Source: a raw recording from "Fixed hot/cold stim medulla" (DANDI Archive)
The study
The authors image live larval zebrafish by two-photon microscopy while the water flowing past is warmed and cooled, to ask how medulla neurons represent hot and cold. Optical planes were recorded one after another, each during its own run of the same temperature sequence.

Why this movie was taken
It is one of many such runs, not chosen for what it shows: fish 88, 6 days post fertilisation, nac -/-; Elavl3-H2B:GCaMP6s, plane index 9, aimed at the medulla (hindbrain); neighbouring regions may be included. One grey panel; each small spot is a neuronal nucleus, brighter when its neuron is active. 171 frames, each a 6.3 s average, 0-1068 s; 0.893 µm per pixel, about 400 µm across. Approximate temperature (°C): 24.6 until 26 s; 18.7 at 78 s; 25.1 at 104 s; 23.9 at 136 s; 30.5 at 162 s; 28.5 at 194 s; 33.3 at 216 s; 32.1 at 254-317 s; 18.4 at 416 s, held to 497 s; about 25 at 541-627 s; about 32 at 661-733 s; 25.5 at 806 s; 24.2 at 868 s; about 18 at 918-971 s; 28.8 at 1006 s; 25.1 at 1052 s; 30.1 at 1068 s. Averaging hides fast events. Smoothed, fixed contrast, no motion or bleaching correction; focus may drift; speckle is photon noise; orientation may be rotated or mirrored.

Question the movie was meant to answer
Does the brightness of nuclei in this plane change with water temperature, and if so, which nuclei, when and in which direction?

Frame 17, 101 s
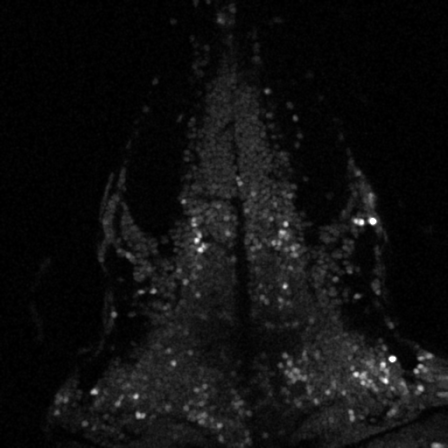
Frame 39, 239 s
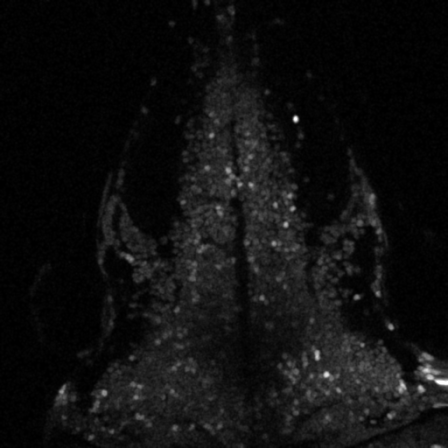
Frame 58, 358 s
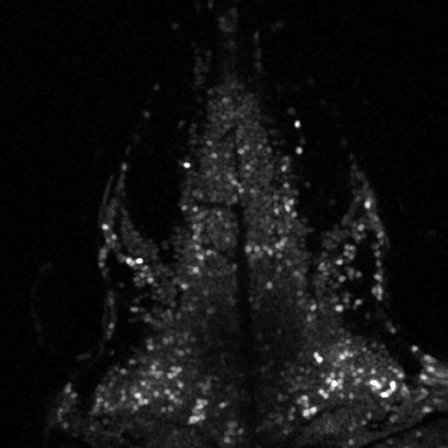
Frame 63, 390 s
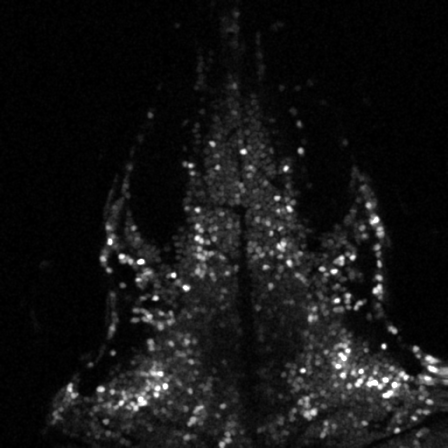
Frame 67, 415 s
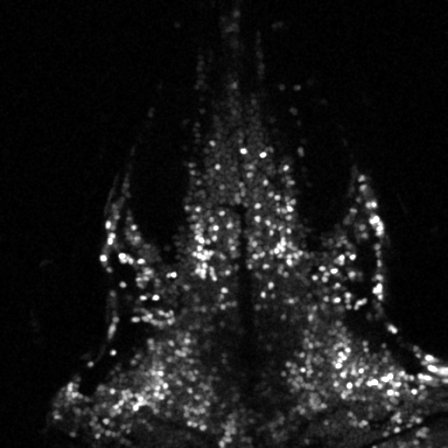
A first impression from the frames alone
A recurring set of warming-linked neurons sits inside the cluster described mainly as cooling-driven. Seen in frames: at least three nuclei keep the same relative positions and stand out at 101, 214, 666, 1005 and 1018 s. One is at the cluster's outer shoulder, one just inside it, and one isolated just beyond the outer corner. All of these times are during or just after warming. The inner one also stands out at 1068 s as the water warms rapidly. In sections of similar depth near neutral water (823 and 854 s) the isolated corner nucleus and the shoulder nucleus are not conspicuous, so focus alone is a weak explanation. In cooling, the brightest cells of the cluster form a different arc. Notes 18-20 mention only an outer group that outlasts the burst, and the summary names few warming cells. Inference: hot- and cold-responsive neurons may be intermingled in this cluster, with the warming set hidden by the larger cooling response. The set also coincides with the heat-linked bursts, so it could be part of a motor or arousal ensemble.

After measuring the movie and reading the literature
A few warming-driven neurons among many cooling-driven ones
In one zebrafish larva, in a hindbrain cluster where cooling lights up far more neurons, two neurons on one side lit up in all six main periods of warming and stayed weak in the four main periods of cooling, and two similar but less fully tested neurons were found on the other side.

The strongest limit comes first: there is no movement record, and the cells also share some activity without warming. The cause is therefore untested.

Most responsive nuclei in the lateral hindbrain cluster of this larva brighten as the water cools. The reader proposed that three nuclei at its outer corner do the reverse. Two do. Shoulder and inner brightened in 6 of 6 main warming ramps, including both ramps the reader had not listed, with responses of 2.2-6.2 and 4.0-5.1; in the four main coolings they reached at most 1.0 and 1.1. Of 134 nuclei on that side only these two exceeded AUC 0.85, and no circular shift produced one. The strict ordering favours cooling in 42 and warming in 2 of the 134.

They follow rising temperature rather than heat. Onsets occur at about 18-24 °C in cold-start ramps and 28-33 °C in hot ones, and both return to baseline within holds at 25 or 32 °C after a lag. Shoulder is weaker in two hot ramps; inner's peaks are clipped.

The third, isolated nucleus fails. It skips the 497-541 s ramp and lights in steady cold. One uniform 'warming set' is thus not supported.

The opposite side offers 2 of 105 nuclei, chosen by the same score. One, (84,425), passes every check. The other, (93,393), overlaps in order and its focus control fails in places.

Focus drift is a serious concern, since warming moves the tissue by up to 5 pixels. Matched non-warming frames show shoulder at 30 against 172 and inner at 53 against 234, and neighbouring nuclei do not rise with warming. Matching is imperfect, but drift is an unlikely cause for these two.

A motor or arousal state is the main rival. At 434-440 s, in steady cold water, all five nuclei rise together, at about a third of shoulder's and inner's ramp peaks; three rise again at 949-961 s, and off-ramp correlations reach 0.70. On the other side, a strong medullary burst at 729 s hardly involves shoulder and only weakly inner. Tail tracking would decide.

Nothing repeats at this strength in the three other movies that show the cluster: the best cells reach AUC 0.74-0.82. The claim is limited to one plane of one fish.

No source paper was found. The nearest opened work, mouse lamina I, also shows a cooling-preferring relay with a few heat cells; only the location here would be new. Heat-responsive zebrafish hindbrain cells are recalled, not verified. The observation is real for two cells and modest in interest.

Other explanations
1. Motor, arousal or other network state evoked by warming, about 30%; the leading rival, NOT excluded. For: shared events without warming at 434-440 and 949-961 s and off-ramp correlations of 0.24-0.70; some medullary bursts coincide with ramps (214, 653-666, 1005 s). Against: correlation with the medulla burst measure is -0.11 (shoulder) and 0.00 (inner); at the 729-735 s burst in steady 32 °C shoulder is 32-39 and inner 90 then 44, against about 200-250 in ramps. That measure is not movement. 
2. Focus or tissue drift, about 7% for shoulder and inner. For: warming shifts the image by up to 5 px. Against: best matched non-warming frames give 30 against 172 and 53 against 234, smallest ratios 1.6 and 2.8; both are near baseline at high shift (132-145, 182-188, 572-578 s); neighbours do not rise. Matching is imperfect (r 0.68; adjacent frames 0.73-0.85). Left side: (84,425) 124 against 11, smallest ratio 7.6; (93,393) 112 against 31, smallest ratio 0.9, at r 0.57, so focus is not excluded for (93,393), nor for the isolated nucleus (0.9). 
3. Rebound from cold, under 5%: three of six ramps begin at 24-29 °C, not after cold. 
4. Flow or valve artefact, about 3%: cooling also uses flow, but no flow record exists. 
5. Chance or selection, under 3% for the right pair: 0 nuclei above 0.85 in every shift, and 2 of 2 unlisted ramps confirmed for each. The left pair was chosen by the score it is reported with.

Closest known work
Nearest opened: PMC8374708 (passages read), mouse lamina I projection neurons imaged in vivo. Same: unexpected preference for cooling, cooling responses that decline in stable cold, some heat-responsive cells. Different: mouse spinal cord; hot responses mostly at noxious temperatures and sustained, not transient responses to mild warming. Left as new: only the location, a few warming-linked nuclei inside a cooling-dominated larval zebrafish hindbrain cluster. 
PMC10611468 (opened by word search): thermosensory thalamus review; no zebrafish. 
PMC13171105 (abstract only): cold-selective mouse lamina I cells. PMC10624821 (abstract only): Drosophila ON responses to thermal change, regardless of direction. 
Recalled, not found or read: larval zebrafish hindbrain heat ON/OFF and rate cells from the Haesemeyer group; if right, the cell type is known.

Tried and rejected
Counting warm cells by episode thresholds did not beat its shift null: right 5 against mean 2.2, max 6; left 2 against mean 1.4, max 4. The claim therefore rests on frame-wise AUC and strict order, not on that count. The isolated nucleus was rejected as warming-specific. My first draft said that responses were about equal from cold and warm starts; dropped, since shoulder (2.2-6.2) and (93,393) (1.6-9.3) vary and inner is clipped at or above 245 in 9 frames. 'Silent when warming stops' was also dropped in favour of a 6-30 s lag. A first registration attempt failed on a library argument. Matching cells across planes was not possible. 
Raw-data handling: 6.3 s averaging hides fast events and movement and blurs frames such as 1005 s, so brief motor bursts cannot be told from slow responses; clipping flattens inner's peaks; a single uncorrected plane allows focus drift. Averaging and clipping cannot by themselves produce opposite signs in neighbouring nuclei; drift could, and was only partly controlled.

